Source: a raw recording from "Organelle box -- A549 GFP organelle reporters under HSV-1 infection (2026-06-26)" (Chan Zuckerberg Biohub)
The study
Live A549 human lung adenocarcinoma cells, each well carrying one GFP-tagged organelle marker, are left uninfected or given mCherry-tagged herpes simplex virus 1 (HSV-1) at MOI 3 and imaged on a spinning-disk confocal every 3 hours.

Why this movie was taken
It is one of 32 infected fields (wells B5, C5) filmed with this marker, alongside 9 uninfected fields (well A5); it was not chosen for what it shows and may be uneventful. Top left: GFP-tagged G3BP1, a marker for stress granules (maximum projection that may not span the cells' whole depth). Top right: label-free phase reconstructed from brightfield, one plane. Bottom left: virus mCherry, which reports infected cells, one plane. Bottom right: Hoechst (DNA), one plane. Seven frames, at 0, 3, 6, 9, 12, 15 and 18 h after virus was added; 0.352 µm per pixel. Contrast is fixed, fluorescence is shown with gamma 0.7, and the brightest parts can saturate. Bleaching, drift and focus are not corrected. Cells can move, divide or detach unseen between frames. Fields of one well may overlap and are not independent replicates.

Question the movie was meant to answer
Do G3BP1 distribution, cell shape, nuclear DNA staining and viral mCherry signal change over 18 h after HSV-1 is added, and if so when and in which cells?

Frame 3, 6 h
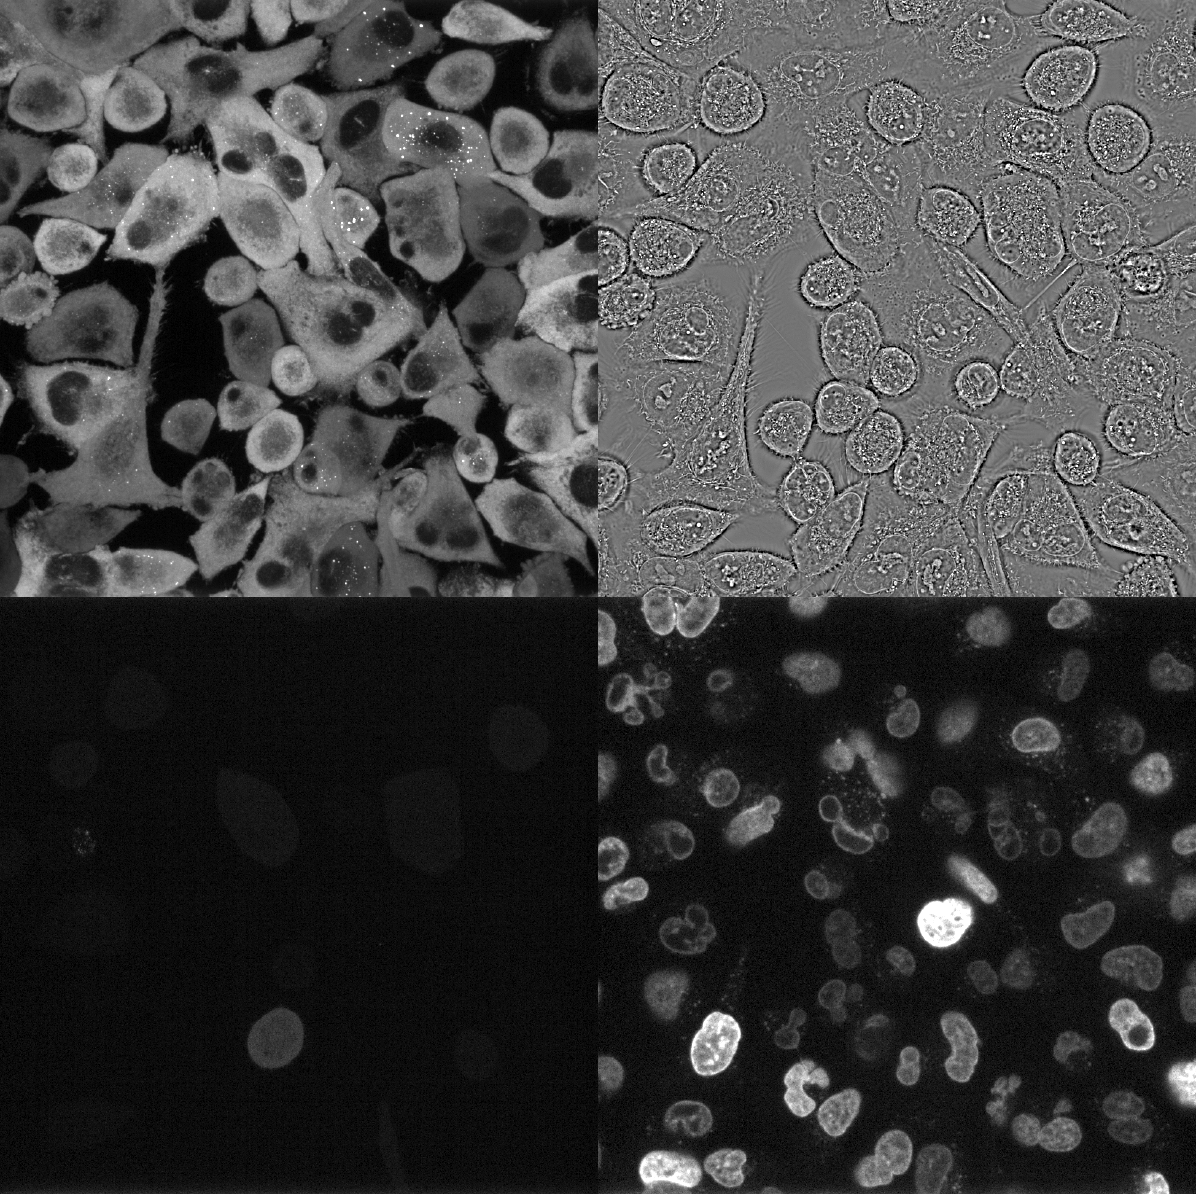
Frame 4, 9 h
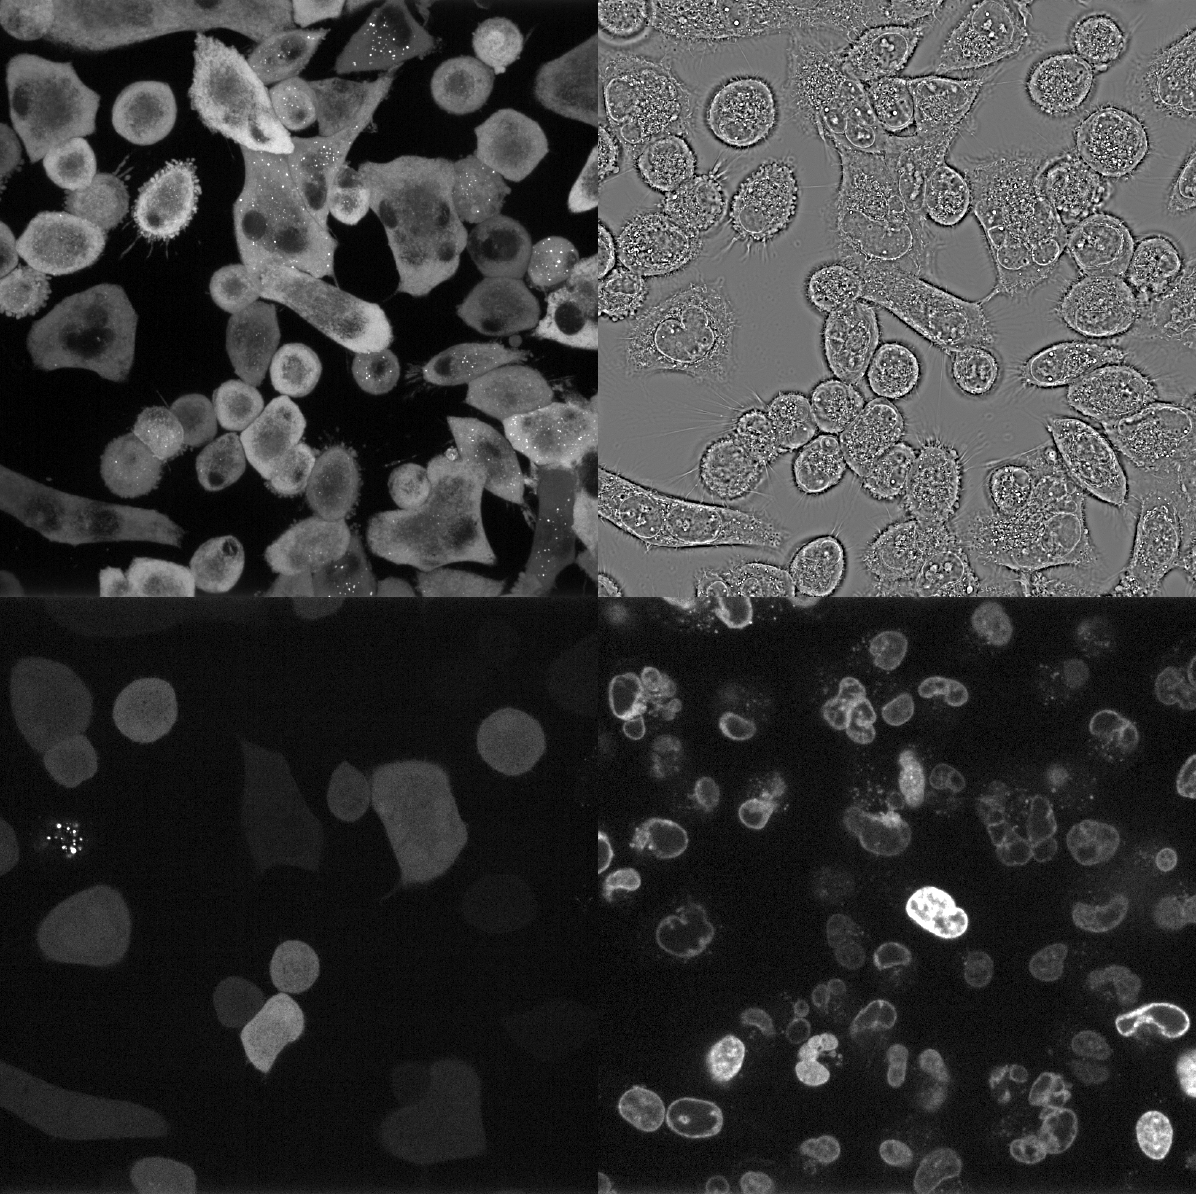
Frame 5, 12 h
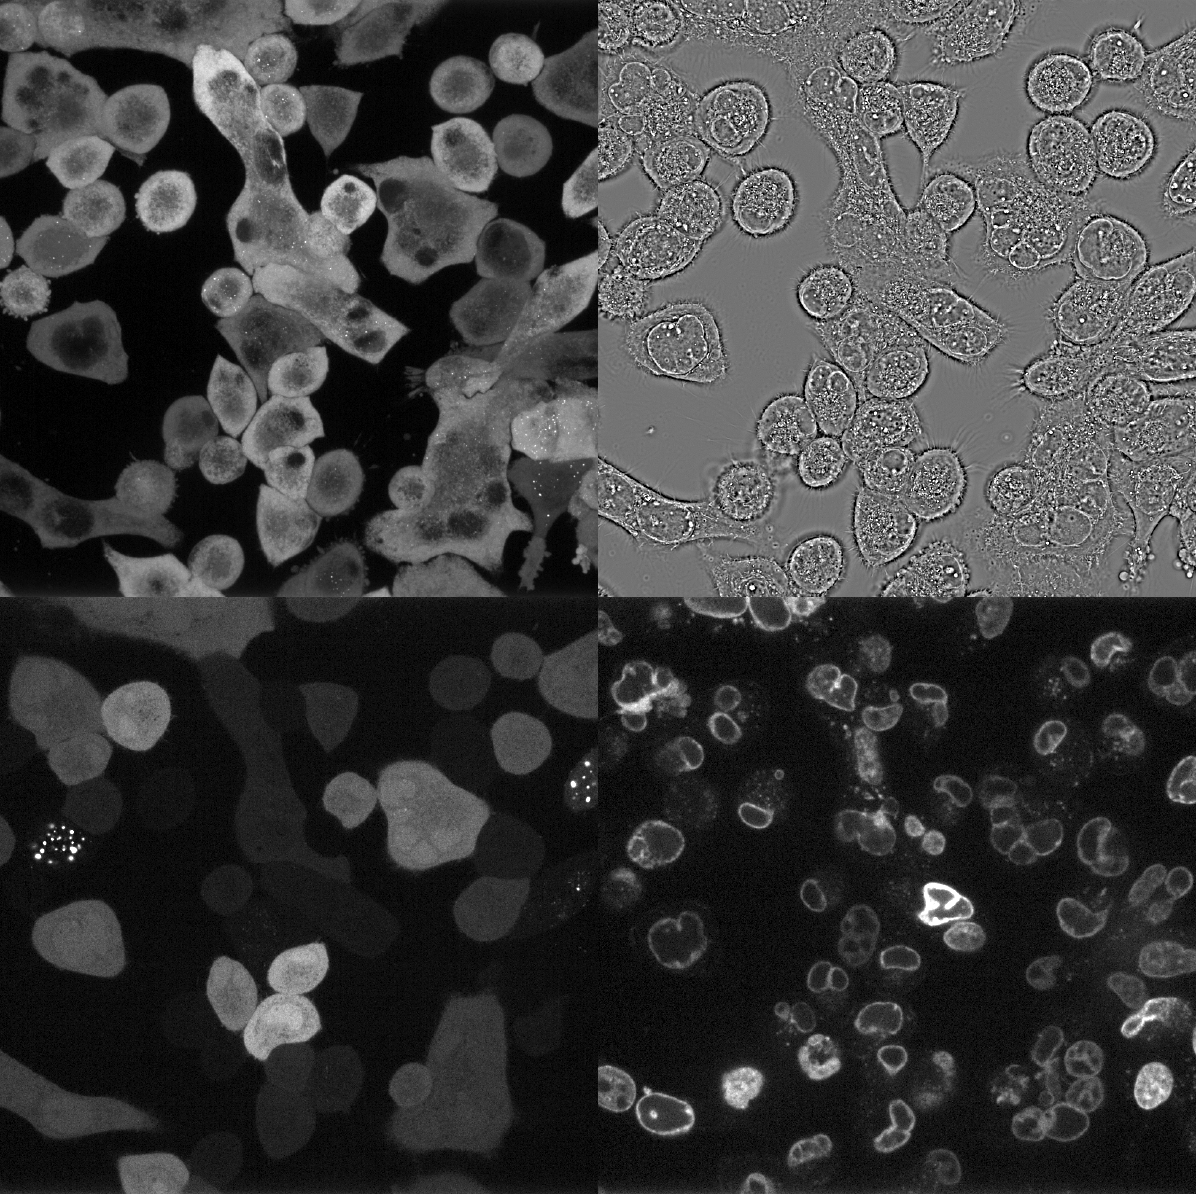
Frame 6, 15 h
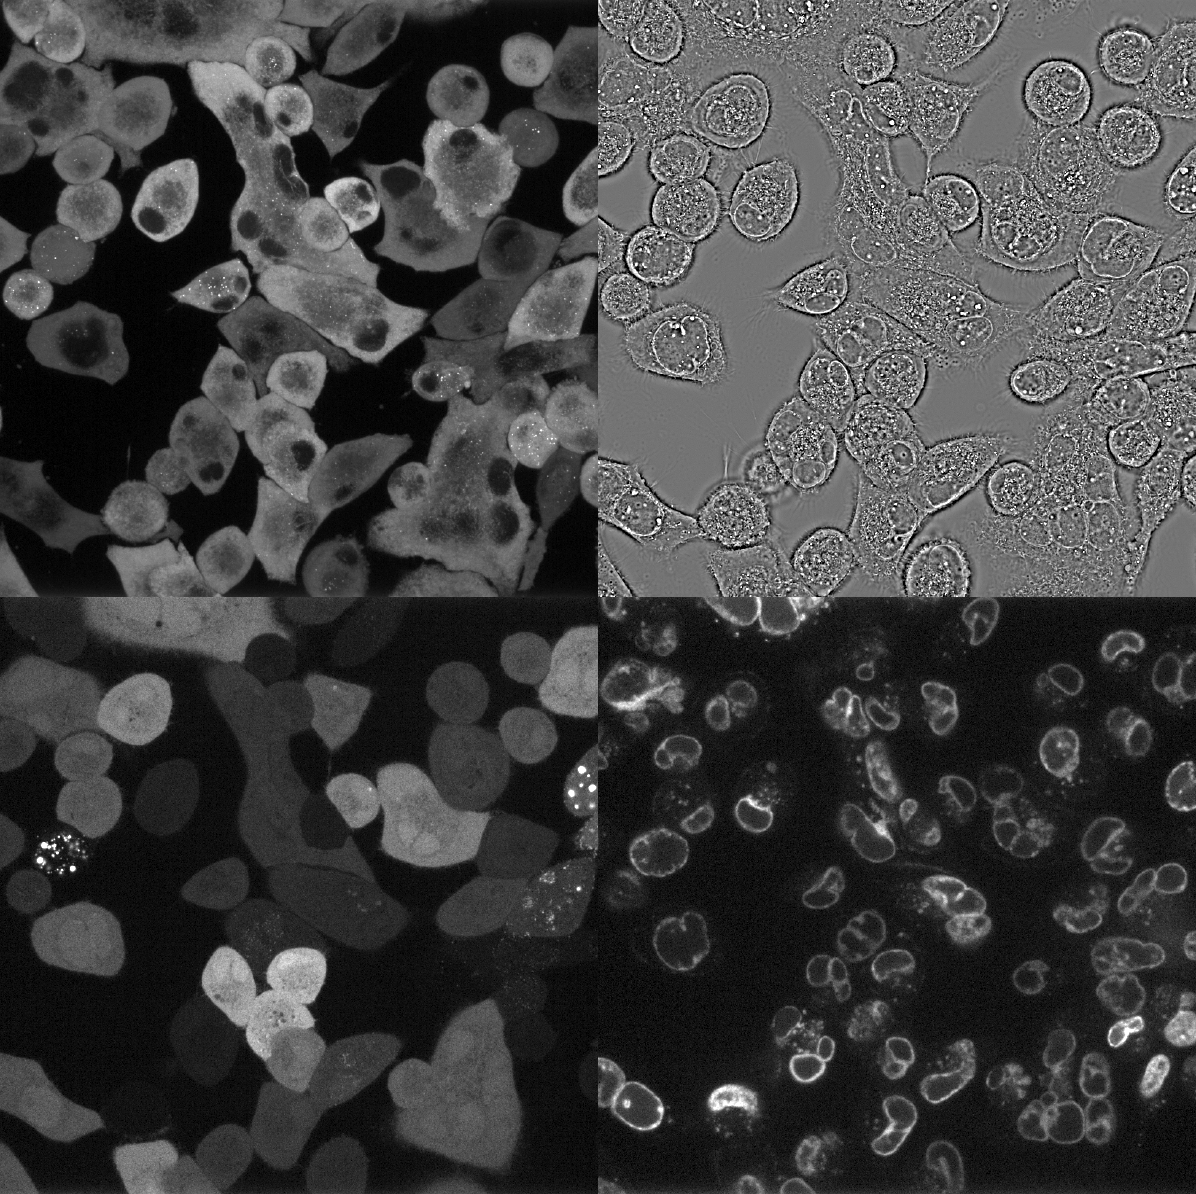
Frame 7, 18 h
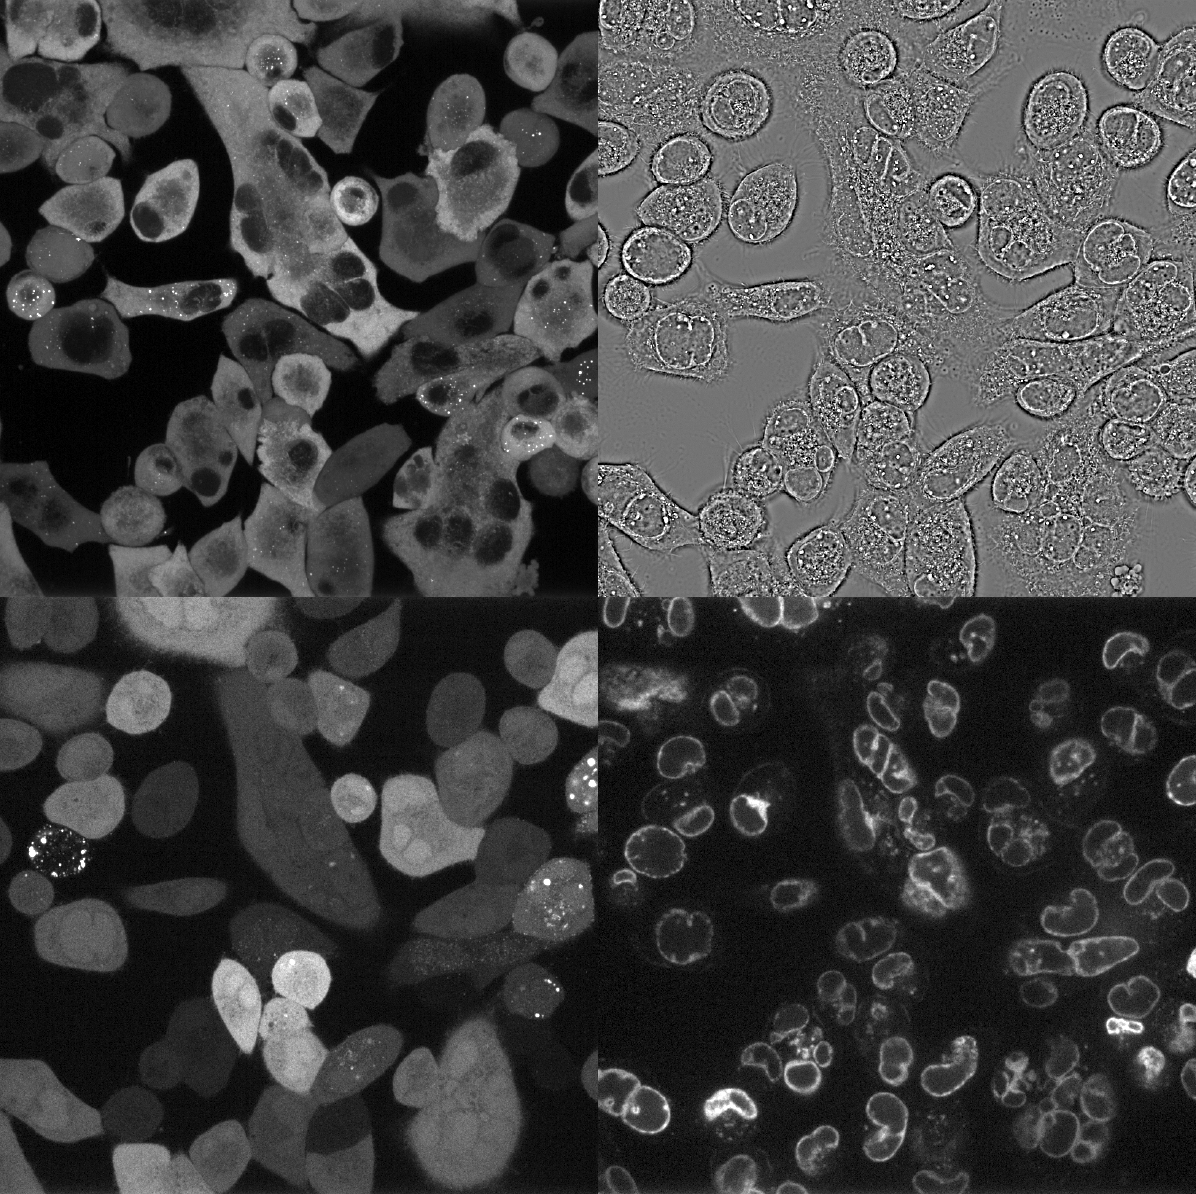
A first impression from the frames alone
Two waves of G3BP1 foci with opposite relation to viral mCherry. Seen: foci are mainly in mCherry-dark or very faint cells at 6–9 h, drop at 12 h, and return at 15–18 h mostly in mCherry-positive cells, while the brightest cells mostly stay diffuse. Established: HSV-1 counters PKR and degrades mRNA, and A549 cells can form stress granules or small RNase L-dependent G3BP1 bodies. Inference: the waves may be different assemblies, or the early foci may belong to cells whose reporter is held back by translation arrest. Because mCherry spreads to nearly all cells, part of the shift is expected even if foci form independently of it.

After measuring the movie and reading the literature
Cells with early granules show virus marker late
In four filmed fields of herpes-infected lung cells, cells that had bright G3BP1 granules but no red virus marker at 9 h were more often still unmarked at 15 h (10 of 24) than equally dark cells without granules (8 of 81); why is not known, and the suggested later switch of granules to red cells did not hold up.

The suggested switch, early granules in virus-dark cells and late ones in virus-positive cells, did not survive correction. At 18 h the mCherry association was 0.43, 0.57, 0.42 and 0.50 in four infected fields, where 0.5 means none; every interval includes 0.5. Nearly all cells are red by then, so granules in red cells are expected. Nucleus-based values are all below 0.5.

The rest is partly right. G3BP1 points are plain. At 9 and 12 h they avoid mCherry-bright cells in 4 of 4 fields; at 6 h almost every cell is dark, so nothing can be said. The 12 h dip is clear in the main movie and B5_6 and slight in C5_4 and B5_0. Artificial points were recovered at 0.42-0.69 at 9, 12 and 18 h. Controls support infection dependence from 6 h on, imperfectly: uninfected fields scored high at 0-3 h, had lower recovery and gave some false-positive cells.

Tracking gave the more interesting result. Among cells dark at 9 h, 10 of 24 with foci and 8 of 81 without were still dark at 15 h; mCherry was 0.47-fold (p 0.0003), also after GFP matching and with other thresholds. All four fields point this way at 15 h, two individually below 0.05, and the main movie shows no difference by 18 h. Foci at 6 h do not predict mCherry at 9 h, though they do at 15 h. Of 14 tracked dark foci cells that turned red, 12 had lost most foci by the first red frame; 5 others stayed dark.

Late foci are mixed: 15 of 30 tracked cells had none called at 9-15 h, 8 had them at 9 h, and bright syncytia gain them.

Cause is untested. Arrest of translation could hold the reporter back, or less or later virus could produce both foci and delay; I favour the latter slightly. Bystander granules remain possible. One marker cannot separate stress granules from RNase L bodies.

Projection cannot create the points but can assign them to an overlapping neighbour. Links are automatic, partly eye-checked, biased to cells that stay put, and syncytial nuclei are counted separately, so p values are optimistic.

The nearest opened paper, PMC13431489, already shows live G3BP1 granules with reduced translation after HSV-1 in HT1080 cells. What remains is the per-cell link to later reporter. The record has no paper, and a key VHS paper could not be opened.

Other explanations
1. Stage or dose as common cause: cells reached by less or later virus show foci because they are earlier in infection. For: foci mostly gone when mCherry appears (12 of 14); foci nuclei at 9 h have lower ring/core Hoechst in 4 of 4 fields. Against: not separable from arrest here. About 0.45.
2. Uninfected bystander granules, infection arriving later. For: virus-dark cells; precedent with calicivirus. Against: some foci persist for hours, unlike the fast-disassembling precedent. About 0.15.
3. Late foci are early-type foci seen after mCherry has spread. For: AUC near or below 0.5; 8 of 30 tracked 18 h foci cells had them at 9 h. Against: 15 of 30 had none called at 9-15 h; 11 of 68 cells mCherry-positive and foci-free at 12 h had foci at 18 h; bright syncytia in B5_6 and B5_0 gain foci. Main explanation about 0.45.
4. Two molecularly distinct granules: untestable with one marker, about 0.2.
5. Measurement. Maximum projection of GFP against one-plane mCherry and Hoechst cannot create the points but can give one cell's foci to an overlapping neighbour. Split nuclei and syncytia counted as several cells break independence and may make foci-free cells look brighter; not tested. As full cause of the early association about 0.1, of the forward difference about 0.15.

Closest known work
Nearest opened: PMC13431489 (passages), HSV-1 at MOI 1 in live HT1080 GFP-G3BP1 cells; granule-bearing cells rise at 24 and 36 h, replication-competent virus needed, fewer with PERK inhibitor or without STING, low translation in granule cells, formation 'varies dynamically'. Same: G3BP1 foci in a minority of cells after HSV-1, followed live. Differs: cell line, times, and in the passages read no per-cell viral reporter or tracking. Left as new: the per-cell forward link from early foci to late reporter.
PMC9327678 (opened): no PABPC1 foci with vhs-GFP HSV-1, read as no stress granules.
PMC8976915 (opened): paracrine G3BP1 granules in uninfected bystanders of calicivirus.
PMC10374626 (word search only): single-cell HSV-1; no match for stress granule or G3BP.
Abstract openings only: PMC10695362, Sendai/RSV stress granules, with a title reporting interference with viral protein expression; PMC7008361, RNase L bodies distinct from stress granules.
Not available: Burgess & Mohr 2018, PMC6052315, on HSV-1 VHS and stress granules, the most relevant unread paper.

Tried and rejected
Rejected: the opposite relation, after correction for the frame-wide mCherry rise. Whole-cell watershed merged neighbours and was dropped; pixel ranks (11), superpixels (17) and nucleus assignment (25) were used instead. Scripts in checks failed; a check gave no output and was rerun as 11. Not decisive: chromatin margination (lower in foci cells at 9 h in 4 of 4 fields, mixed at 18 h). Unfavourable: false positives in controls (11 of 32 A5_4 nuclei at 3 h and 7 of 43 at 12 h); no 6 h to 9 h prediction. Not run: a manual cell-by-cell check of all links, removal of syncytia from the forward test, the other 28 infected fields, and any arrest, PKR, RNase L or composition test, which these films cannot give.

